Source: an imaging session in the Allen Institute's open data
# A presumed interneuron in motor cortex that nearby stimulation sets off, but that follows the crowd

In this session a mouse earned water through the activity of one neuron in its motor cortex, and the experimenters chose a cell they believed to be inhibitory. That cell proved remarkably easy to excite. Brief flashes aimed at pyramidal cells close to it drove it, at their strongest, about as hard as anything it did during the task.

Yet the natural activity of those pyramidal cells said little about when it would be active. During the task the cell followed a broad wave of activity that involved nearly half the imaged population and built up as the water spout came near. It had kept the same company before the task began, and over 90 trials it showed no clear sign of learning. Its response to stimulation was local, while its everyday partners were scattered across the field.

## The circuit and the experiment

Layer 2/3 of motor cortex contains excitatory pyramidal cells, which fire sparsely, and inhibitory interneurons, which collect input from many pyramidal cells and inhibit the neighbourhood in return. Here two-photon calcium imaging followed 483 cells, 170 µm deep in the primary motor cortex of a ten-month-old female mouse. The light-gated channel ChRmine was genetically directed to excitatory neurons, so a second laser could fire chosen pyramidal cells.

In the task, a tone started each trial with the spout out of reach. Fluorescence of the "conditioned cell" above a threshold stepped the spout closer, with a delay of about half a second. Thirteen steps within ten seconds let the mouse lick for water. The task lasted 17 minutes and followed four minutes of recorded rest.

Before the rest and again after the task, 50 pyramidal cells were targeted one at a time, about 20 times each in random order, with flashes lasting about 85 ms. Flashes at one target disrupted the recording, leaving 49, of which 45 visibly responded. In the second round, the conditioned cell and eight other cells singled out with it were also monitored. I call all nine interneurons, but this is an inference. The session notes describe only the conditioned cell as putatively inhibitory, and no marker confirms any of them.

## Flashes at pyramidal cells recruit interneurons, and hardly ever other pyramidal cells

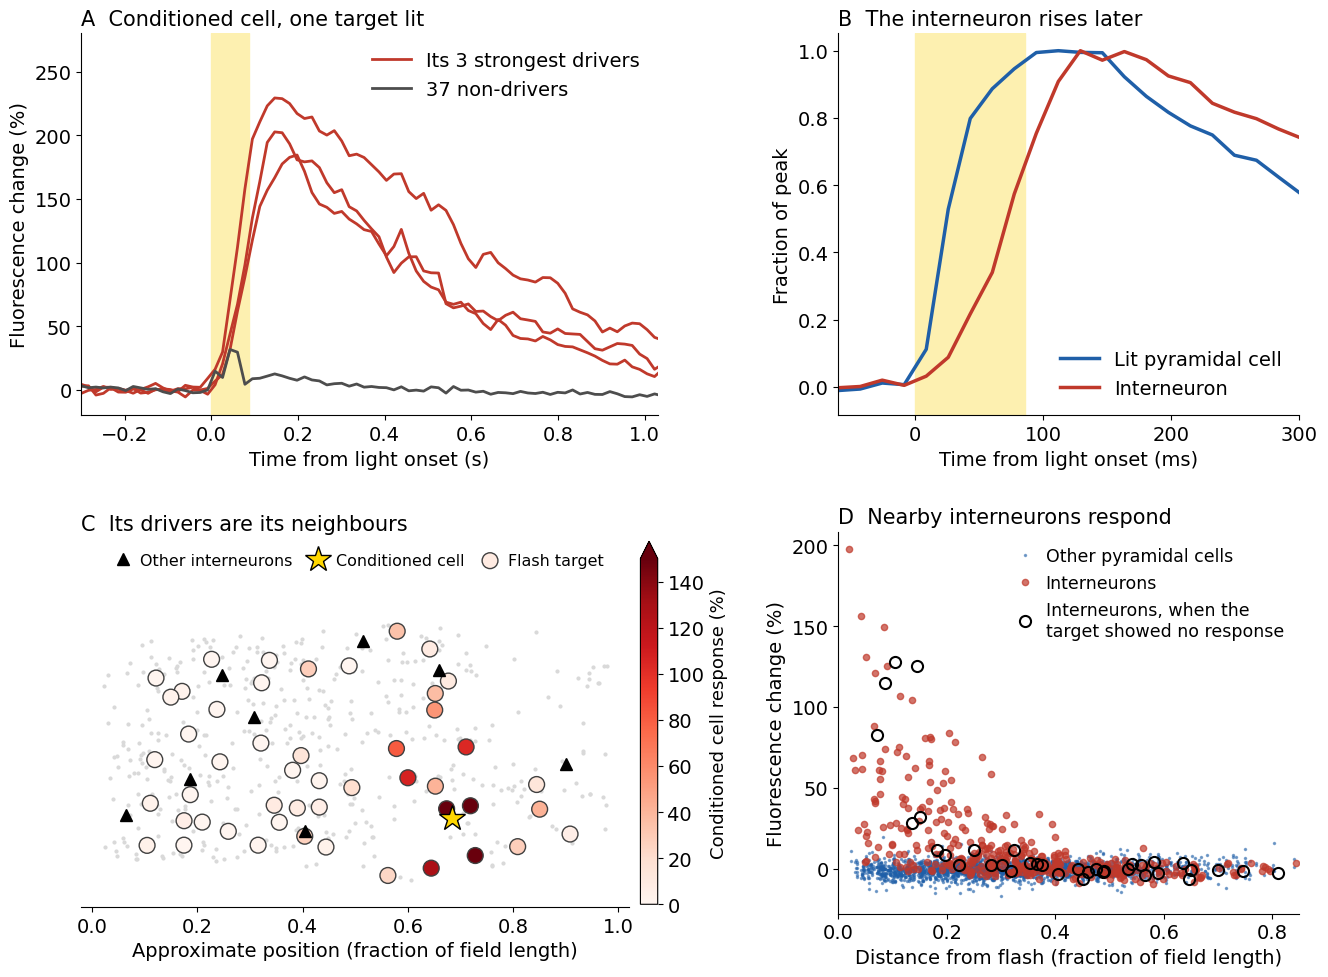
Flashes at 12 of the 49 targets reliably excited the conditioned cell; I call these targets its drivers. The three strongest raised its fluorescence by about 180 to 230% at the peak (panel A), and produced a clear response on 66 of 67 flashes. For comparison, its natural bursts during the task typically peaked at 96% and the largest reached about 240%, on the same readout, which leaves background glow in.

Most of the other interneurons behaved similarly. Eight of the nine had between seven and 14 drivers each, and 41 of the 49 targets recruited at least one interneuron. Altogether 83 of 440 target-to-interneuron pairs responded, or 19%. The median response was a 46% rise over the third of a second after the flash, against 66% in the targets themselves. The pattern repeated across separate halves of the flashes (correlation 0.96).

Between pyramidal cells, only 1 of 2,352 pairs responded. It involved a cell whose image overlapped a responding interneuron, so even this may be spillover. Weak connections that cause no spikes would be invisible here.

The 19% is not a connection rate for interneurons in general. These nine were added after the first round of stimulation, quite possibly because they had responded to it. In mouse visual cortex, Meyer and colleagues (2018, Frontiers in Neural Circuits) stimulated single pyramidal cells and found no followers among the identified interneurons they imaged. They note, however, that in an earlier study by Kwan and Dan, 30% of somatostatin-expressing interneurons followed on nearly every trial.

The interneurons rose later than their drivers (panel B). A stimulated pyramidal cell reached half its peak about 25 ms into the flash, and a following interneuron at about 70 ms. The interneuron was later in 46 of the 49 pairs with large responses and kept rising after the light went off. These timings are approximate, because each image took 17 ms and the flash contaminates the signal. A previous flash to one of the same interneuron's drivers, about a second earlier, made little difference to the next response (56% against 59%).

Other work suggests a mechanism. Pyramidal synapses onto somatostatin-expressing Martinotti cells facilitate, growing stronger through a rapid train of spikes until one pyramidal cell can fire its target (Obermayer and colleagues, 2018, Nature Communications). Single spikes, in contrast, recruit parvalbumin interneurons and have little effect on somatostatin cells (Jouhanneau and colleagues, 2018, Nature Communications). A large, delayed response to a sustained flash fits the somatostatin type, and that is my guess for these cells.

## Each interneuron answers its own neighbourhood

What mainly made a target a driver was where it lay. Positions here are approximate, inferred from the background signal that neighbouring cells share. The conditioned cell's six nearest targets all drove it, the two closest most strongly, and all 12 drivers lay within a quarter of the imaged field's length (panel C).

The same rule held across the interneurons (panel D). Within a fifth of the field's length, 63 of 103 pairs responded, or 61%. Beyond a third, only 1 of 213 did. Distance, together with each interneuron's overall responsiveness, accounted for about three quarters of the variation in response size. Pyramidal cells at the same short distances stayed quiet, with one response in 598 pairs. The pattern suggests that these interneurons pool excitation densely from the patch of cortex around them.

Interneurons on opposite sides of the field therefore had almost entirely separate drivers, but this left only a modest mark on natural activity. During the task, those on the same side correlated at 0.39 and those on opposite sides at 0.29. Across all nine the average was 0.36, or about 0.25 after removing background fluorescence, against 0.04 among the pyramidal targets. Interneurons in separate neighbourhoods still rose and fell together, which points to a source of drive common to them all.

## A flash probably excites more than its target

It is tempting to read each response as one pyramidal cell firing one interneuron, but the target's own response mattered surprisingly little. Four targets showed no response in either round, yet flashes at three of them still recruited nearby interneurons, by up to 128% (open circles in panel D). One was the conditioned cell's fourth strongest driver.

Across targets, the size of a cell's own response did not predict how strongly it recruited interneurons (correlation 0.10). From flash to flash, a near doubling of the target's response went with only a small increase in the interneuron's, from 53% to 63%.

The light may therefore also fire unmonitored cells or fibres right beside, above or below the target, whose combined input recruits the interneuron. Direct excitation of the interneuron's own dendrites would also fall off with distance and cannot be excluded. It seems less likely, because these cells should lack the channel and rose later than the cells lit directly. The session shows strong local recruitment, but not that one pyramidal cell is enough.

## The mouse succeeded without the cell becoming more active

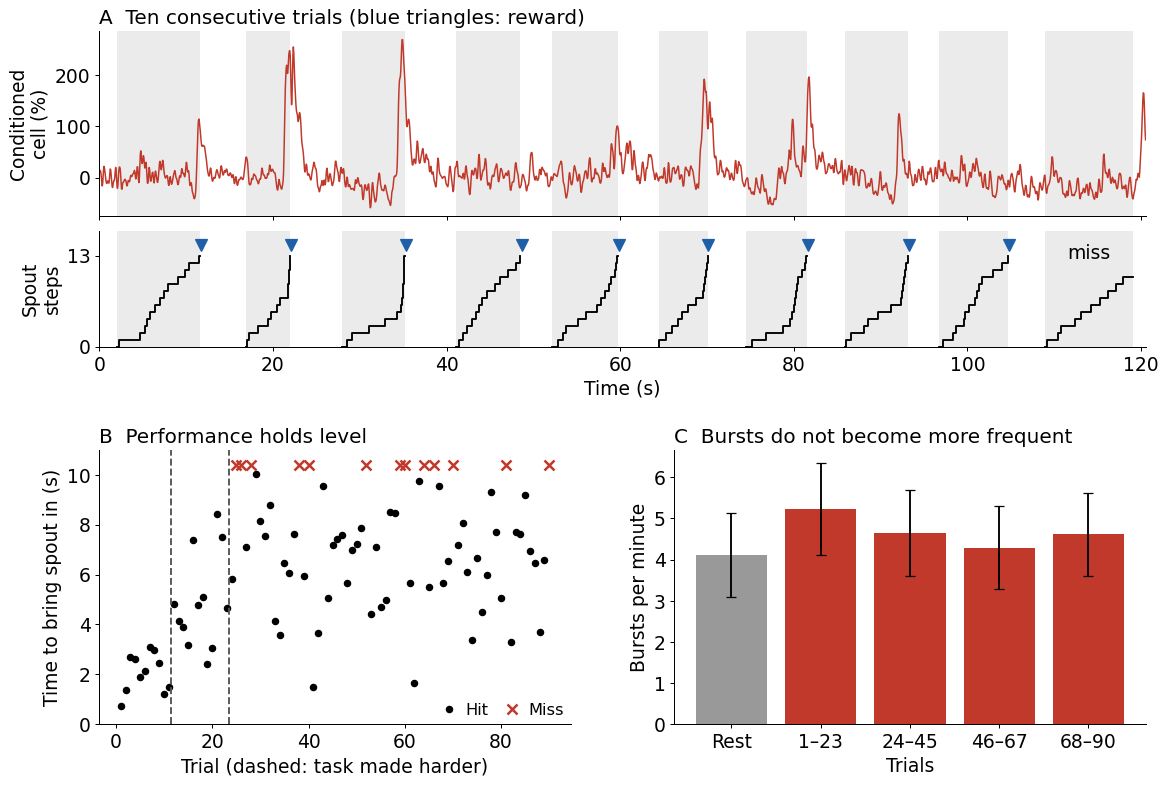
The conditioned cell had a restless baseline interrupted by large bursts, meaning rises of more than 70% above its usual fluorescence once background is removed. It produced 81 bursts during the task, typically lasting 1.3 s. Panel A shows how both kinds of activity moved the spout during the shaded trial periods: a slow creep, often followed by a final rush.

The experimenters made the task harder twice (panel B). They cut the spout's sensitivity to a third at trial 12 and raised the threshold around trial 24. The median time to bring the spout in lengthened from 2.1 s to 4.7 s and then to 6.6 s. The mouse hit on all of the first 23 trials and on 54 of the remaining 67, or 81%.

At that final difficulty, performance was level. Successive thirds gave 17 of 22, 17 of 22 and 20 of 23 hits, and trials did not get reliably faster, although the reward was enlarged twice. The cell burst 4.1 times a minute at rest, and 4.7, 4.3 and 4.6 times a minute in those thirds (panel C). Its average activity within trials tended to fall (p = 0.08).

Much of the success came cheaply. Like the rest of the field, the cell was about 12% brighter in the task than at rest, which left its usual fluorescence just above the threshold. Baseline fluctuations, which include measurement noise, were enough to move the spout, and 80% of the steps occurred outside bursts. A burst finished 34 of the 54 hits, while the other 20 arrived by creep. No miss contained a burst in time to help. Replaying the cell's task activity against shifted trial start times yields 76% hits, with a chance range of 71 to 82%. The real 81% lies within it.

One result does resemble learning. The cell's activity in the last second before the spout arrived tripled between the easy opening trials and the hard ones, the 13th largest increase among the 483 cells. But a harder task makes trials end on larger events even if the cell is unchanged, and this measure did not grow once difficulty was fixed.

In a larger study of this task, conditioned neurons roughly doubled their activity within 40 trials (Daie and colleagues, 2026, bioRxiv preprint). This cell showed no lasting increase. One session cannot show that interneurons are harder to train. A mouse already rewarded on four trials in five may simply have had little reason to change.

## The population rises as the spout approaches, and the conditioned cell follows

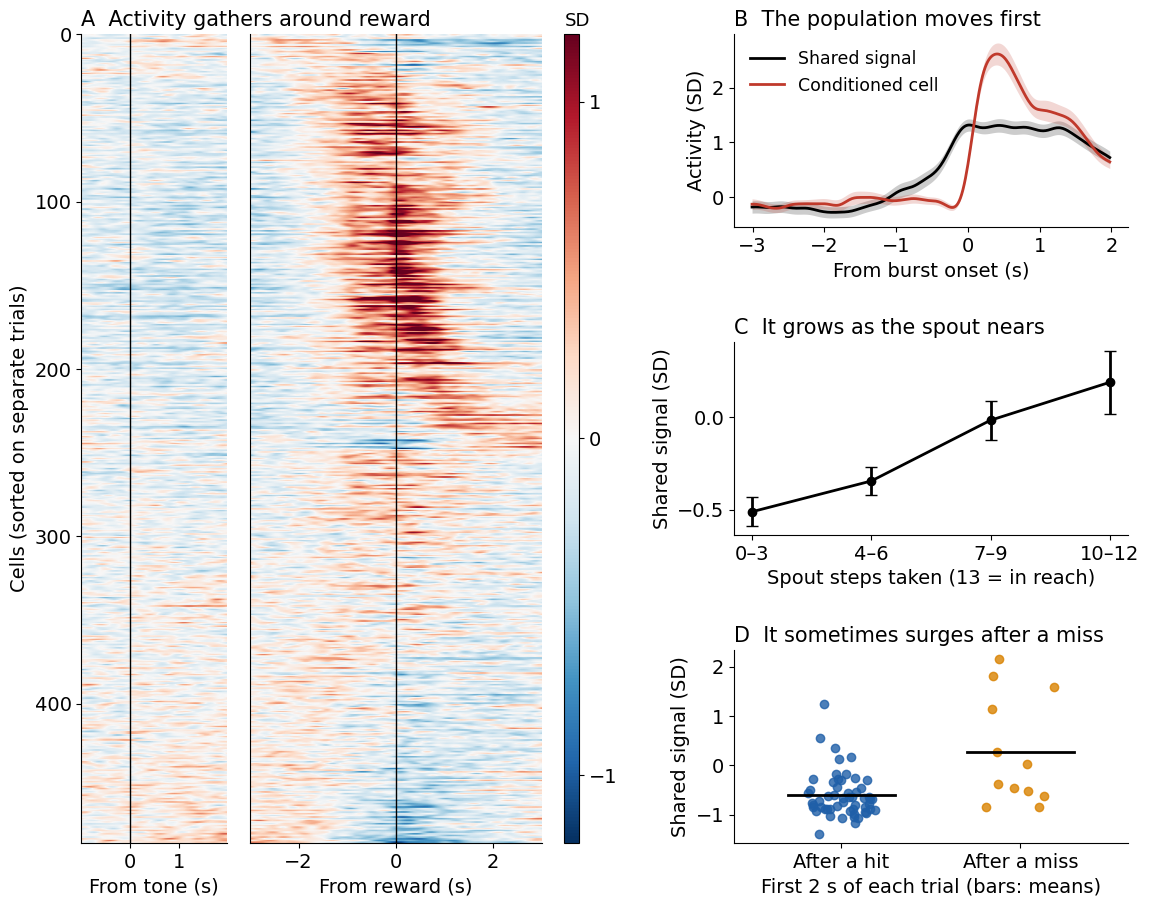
The start of a trial barely registered in the cell bodies. No more than three of the 483 cells changed reliably in the second after the tone, although the surrounding tissue brightened by about 2%, so abruptly that this may be optical. Activity gathered at the other end of the trial (panel A). In the last second before the spout arrived, 222 cells (46%) were more active than early in the trial and 60 (12%) were less active. Just after reward, 40% were raised and 20% suppressed. Seven of the nine interneurons joined the rise before arrival.

This pattern repeated across alternate trials (correlation 0.89). It did not come from background glow, since between 207 and 238 cells rose whether the background was fully subtracted or left in.

The strongest pattern of joint fluctuation among the other cells, which I call the shared signal, carried about 8% of their variance. It correlated with the conditioned cell at 0.54 and led it by about a quarter of a second, with a lead in every quarter of the task. It was already climbing before the cell's bursts began (panel B). It also rose on hits that ended without a burst, by 1.3 standard deviations against 2.1 with one. The wave therefore does not need the conditioned cell to burst.

Across trials, the shared signal tracked the spout more closely than the clock. Outside bursts and before any lick, it climbed by about 0.7 standard deviations from the farthest positions to the nearest (panel C). The climb was only 0.4 without the last second before licking, so part of it may be preparation to lick. Its final rise was as large on the 36 trials with no early lick as on the 30 with one.

The conditioned cell's bursts followed a similar gradient, from 1.3 a minute with the spout far away to 19 a minute with it nearly in reach. This suggests a loop. Baseline activity brings the spout closer, the mouse senses it and gets ready to drink, the population becomes active, and the interneuron bursts and finishes the job.

The loop remains a guess. The spout's position is itself a record of the cell's recent activity, so a slow rise in excitability could produce both a near spout and a burst. Replayed activity reproduced part of the gradient, and the real one exceeded it only marginally (p = 0.06). The wave could also reflect whisking, posture or arousal, none of which was available here. The mouse sat in a tube, so there was no running to compare.

## After a miss, the wave sometimes comes late

Trials that followed a miss sometimes began in a different state (panel D). In the first two seconds of these 12 trials, the shared signal averaged 0.9 standard deviations higher than after a hit. Forty-five cells were more active and five less, where shuffled trials give about two of each. The raised cells tended to be those that rise as the spout approaches (correlation 0.62). Four trials supplied most of the effect, and in each the signal surged only after the missed trial had ended.

Most of the difference was present before the tone, and it brought no clear benefit. The mouse hit on 83% of trials after a miss and 80% after a hit. An occasional late bout of readiness or movement seems more likely than an error signal. Timing could also contribute: the next trial came two seconds after a miss, but about five seconds after a reward, and then only once the conditioned cell had quietened.

## The strongest drivers are not the everyday partners

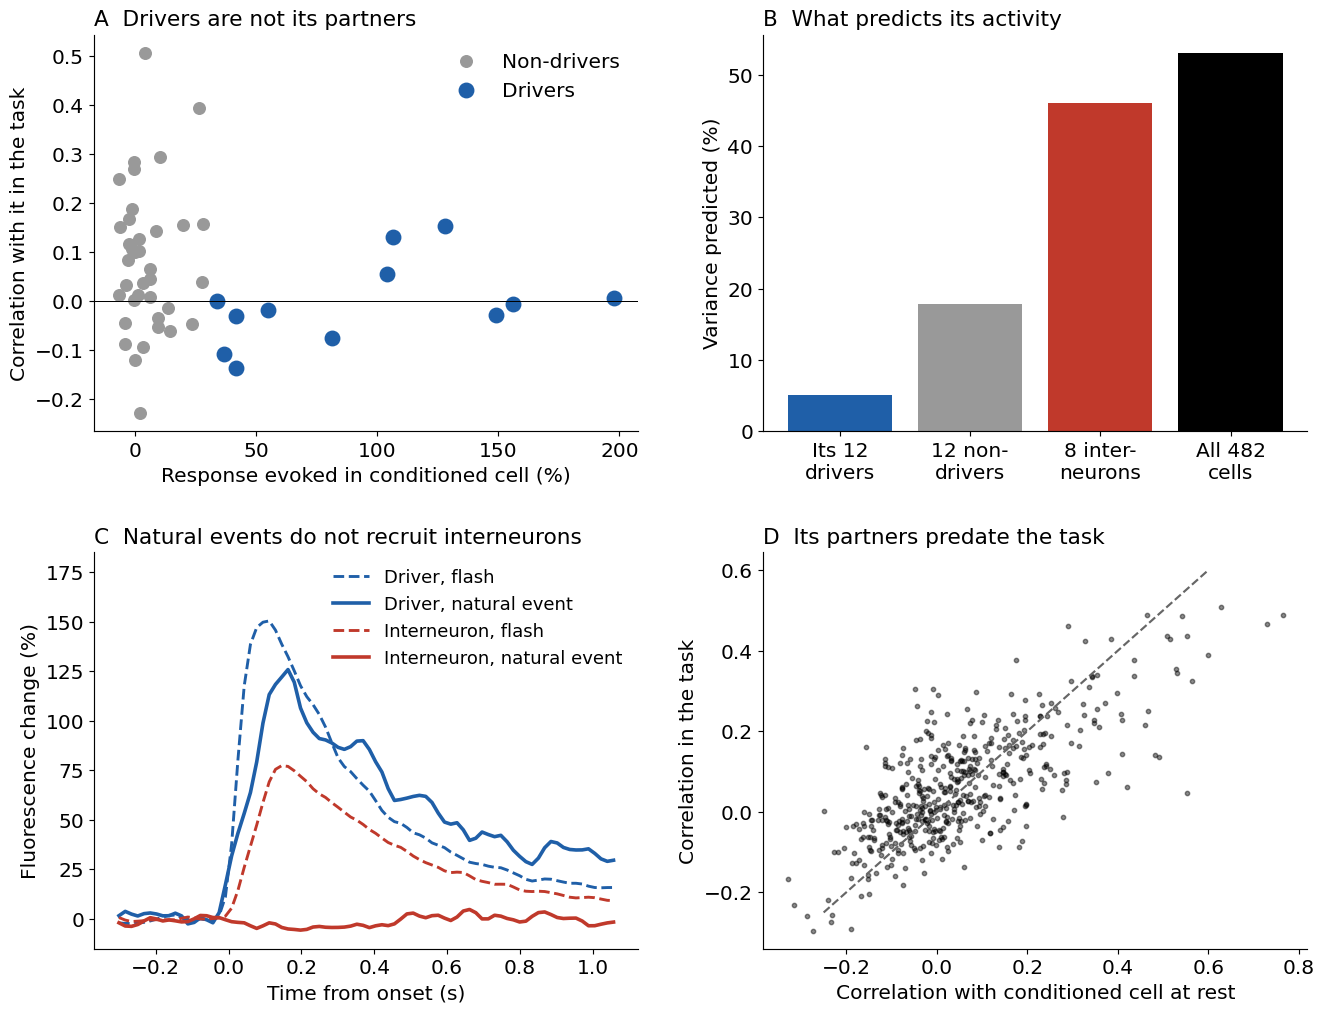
If the mouse had been working the conditioned cell through its drivers, those cells should have been active with it. They were not (panel A). Its three strongest drivers correlated with it during the task at 0.01, −0.01 and −0.03. Across all the interneurons, pairs that responded to flashes were no more correlated than pairs that did not (0.04 against 0.06), and the same held at rest.

Together, the 12 drivers predicted 5% of the conditioned cell's fluctuations in held-out stretches of the task (panel B). Twelve other targets typically predicted 18%, although that gap was not reliable once background was removed. The other eight interneurons predicted 46%, and the whole imaged population 53%.

The drivers seldom fired the way the laser made them fire, and when they came close, the interneurons did not follow (panel C). Sixteen drivers of the various interneurons produced 75 natural events during the task that approached their light-evoked responses in size, averaging a 92% rise against 95%. Their interneurons changed by −3% after these events, against 60% after flashes. The natural events rose somewhat more slowly, which could matter at a facilitating synapse, and the mouse was in a different state. The simpler reading is again that a flash excites more than one cell.

The cells that did accompany the conditioned cell were spread across the field, with near and far cells equally correlated with it (0.06 on average). They were already its partners before the task (panel D). Each cell's correlation with it at rest predicted that cell's correlation during the task (0.73 across 482 cells). The shared signal, too, was as closely tied to it at rest as in the task, at 0.53 against 0.54. The task made use of an existing pattern of joint activity.

## What this suggests about the circuit

These cells were recruited on two spatial scales. Focal stimulation excited the interneurons around it and left distant ones alone. During behaviour they instead rose together across the field, with the conditioned cell trailing the population. Both could come from one arrangement, in which each interneuron sums many nearby pyramidal cells and responds when several fire together. That would scale inhibition to overall activity. This is an interpretation, since no inhibitory effect of these cells was measured, and their shared drive could equally come from outside the imaged area.

All of this comes from one mouse on one day. The interneurons' responses to flashes were measured only after the task, so whether training altered them is unknown. The firmest conclusion is that distance largely set which flashes excited this interneuron, while the population as a whole, far more than the targeted neighbours, told when it would be active.

